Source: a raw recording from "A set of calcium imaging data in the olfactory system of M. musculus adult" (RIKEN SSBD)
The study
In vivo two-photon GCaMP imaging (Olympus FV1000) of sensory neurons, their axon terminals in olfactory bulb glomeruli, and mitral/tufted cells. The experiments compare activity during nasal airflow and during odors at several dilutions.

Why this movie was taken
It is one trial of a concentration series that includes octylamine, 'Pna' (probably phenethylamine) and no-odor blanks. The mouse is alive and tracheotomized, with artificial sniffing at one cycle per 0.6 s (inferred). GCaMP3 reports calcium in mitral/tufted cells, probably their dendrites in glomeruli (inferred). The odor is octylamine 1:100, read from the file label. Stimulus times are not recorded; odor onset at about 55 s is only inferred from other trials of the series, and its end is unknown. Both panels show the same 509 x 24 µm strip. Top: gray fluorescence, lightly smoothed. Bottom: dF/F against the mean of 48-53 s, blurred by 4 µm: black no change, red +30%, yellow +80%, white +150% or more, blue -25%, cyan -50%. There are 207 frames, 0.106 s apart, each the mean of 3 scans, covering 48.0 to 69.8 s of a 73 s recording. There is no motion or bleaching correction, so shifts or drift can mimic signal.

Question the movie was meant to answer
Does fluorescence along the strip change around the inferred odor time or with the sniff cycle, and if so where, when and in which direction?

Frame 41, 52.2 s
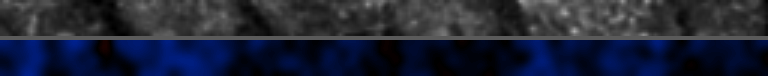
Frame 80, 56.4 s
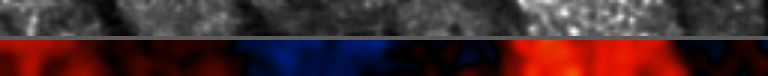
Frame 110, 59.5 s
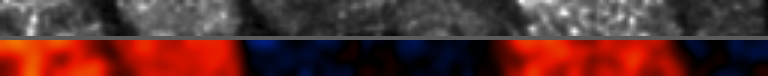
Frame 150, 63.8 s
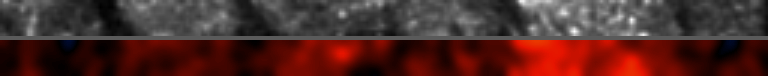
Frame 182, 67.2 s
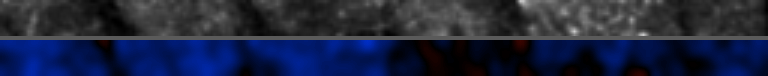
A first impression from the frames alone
Two neighbouring glomeruli are suppressed during odor with different onsets and released near odor end. Frames: the third is below average by 56.4 s, while the fourth is still above average at 56.7 s and joins the reduction by 57.3 s. Both stay low to 61.7 s. At 62.3 s the third is still low while the fourth is near average, and both are raised at 63.8 s. The lag argues against one strip-wide offset. Inference: lateral inhibition spreading from active glomeruli, or glutamate withheld by presynaptic inhibition, with a shorter or stronger path to the third. Direct inhibition of sensory receptors by the amine is another possibility.

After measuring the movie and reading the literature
Two glomeruli dim during odor, one after brightening
In one trial of a strong amine odor, two neighbouring units of a mouse's smell centre fell below their resting signal, but the one that seemed to follow late had first brightened, so the delay is not good evidence that inhibition spread from one to the other.

What could not be tested comes first: there is one octylamine trial, no stimulus trace, no other octylamine dose, and no channel for glutamate, sensory terminals or focus. Mechanism is therefore open.

In that trial two neighbouring glomeruli, G3 and G4, fall below rest during the odor, by 15% and 10% with the sniff rhythm removed. The timing described is there: G3 is down from 56.5 s, G4 only from 57.5 s, and G4 leaves suppression first. A step test supports the G4 fall and both releases, but not the G3 fall in this movie: slow drift after the odor makes steps as large, and G3 later sinks to -23%. The same glomerulus falls by 24% in phenethylamine 1:100, where its onset step passes and it nearly loses its sniff rhythm. G3 suppression is thus clear in 1 of 4 other movies, and the lagged pair in 0 of 4.

The meaning of the lag changes. In the second before it falls, G4 is excited by up to 19%, and it is excited again at odor end. Spill from G5 may contribute, since the gap between them brightens, but G4 is already negative while G5 is still at its height. The delay is the length of G4's own excitation, so it does not show inhibition travelling from G3 or reaching G4 by a slower path.

Why G4 responds twice is untested. It is excited by weak phenethylamine and barely by strong, and shows both humps in 2 of 2 strong-odor movies and 0 of 3 weak or blank ones. This suggests a dose curve crossed twice as odor rises and clears. Yet G5, also weaker at the strong dose, has no offset hump in phenethylamine 1:100, G6 has humps in octylamine without liking weak phenethylamine, and G1 shows offset humps in 3 of 3 phenethylamine movies. Onset excitation, inhibition or adaptation, and an offset response explain the data at least as well. Pure rebound is weakened because G3 rises after odor in 4 of 4 odor movies, two without clear suppression.

Three-scan averaging, spatial smoothing and the strip's narrow excerpt could blur onsets by about 0.1 s and mix gap with glomerulus, but not create a one-second sign change. Small focus shifts remain possible. The blank is not silent: both glomeruli rise there, perhaps from carry-over.

The nearest opened paper, PMC11908152, already reports suppressed and increase-then-decrease M/T glomeruli across concentrations; PMC8059884 reports biphasic responses and matching glutamate suppression. Left as new is one octylamine example: a real but ordinary pattern, with the spreading account not needed.

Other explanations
1) Inhibition spreading with a delay to G4, the first reader's reading (about 10%). For: G4 falls below base about 1 s after G3. Against: G4 is excited in that second. No lagged pair in 0 of 4 other movies supports a general path.
2) z motion, focus or slow drift (about 10% for G3 in this movie, less for G4). For: no z reference, the G3 onset step fails the step test, deeper late dip with a similar pattern. Against: G3 release passes, repeat in Pna 1:100, sniff-locked amplitude falls more than brightness (0.128 to 0.082; Pna 1:100 0.107 to 0.014).
3) Spill-over from G5 as the G4 hump (about 5%). For: the G4-G5 gap brightens with G5 and the half of G4 nearer G5 humps more (+0.20 against +0.13), so some contamination is possible. Against: at 57.2-57.4 s G5 is still about +1.2 while G4 is about -0.1; G4 rises at 56.0-56.1 s, before the main G5 jump at 56.4 s; G6, on the other side, stays within 0.06 during the odor when G5 exceeds +2 in Pna 1:2700 and 1:8100, although real suppression of G6 could hide spill.
4) Display or strip-wide offset or bleaching (about 1%): excluded by opposite signs and recovery.
5) Receptor-level inhibition versus lateral inhibition versus lost glutamate drive: not separated.

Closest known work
PMC11908152 (opened by passages) is nearest. Same: two-photon calcium in M/T glomeruli, some falling further as dose rises and others increasing then decreasing. Differs: awake mice, other odors, amplitude measures.
PMC8059884 (opened by passages): glutamate and M/T calcium together. Same: biphasic (3.5% of glutamate glomerulus-odor pairs) and suppressed responses, more adaptation and less sniff locking at higher dose. Suppressive calcium was nearly always accompanied by glutamate suppression, although in anesthetized mice suppressive components were commoner in calcium (17%) than glutamate (7%) of significant responses. Differs: no ordering between neighbours.
PMC6597857 (opened by passages): artificial inhalation; suppression in 9% of mitral and 2% of superficial tufted cell-odor pairs.
PMC8127944 (opened by passages): M/T glomeruli follow plume concentration, onset and offset left out.
PMC6367436 (abstract only): sparse lateral inhibition. PMC7335155 (abstract opening only): antagonism at receptor neurons.
Left as new: only this octylamine example and its hump timing.

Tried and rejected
Sniff-phase aliasing of single frames: rejected, the lag survives removal of the fitted cycle. Lateral motion: none. Clipping: none in G3 or G4, at most 1.4% in G5. Spill-over from G5 as the whole hump: rejected by timing, partial contamination not excluded. G3 onset as a sharp edge: FAILED in the main movie, so my earlier wording was withdrawn. Shared double hump as proof of a concentration ramp: weakened, since G2 also has both humps in octylamine and G5 has no offset hump in Pna 1:100. Blank as clean control: it rises in G3 (+0.14), G4 (+0.34), G5 (+0.39) and G6 (+0.13), perhaps carry-over odor or valve/airflow change (inference); G3 and G4 show no fall there. Other octylamine dilution: not openable.

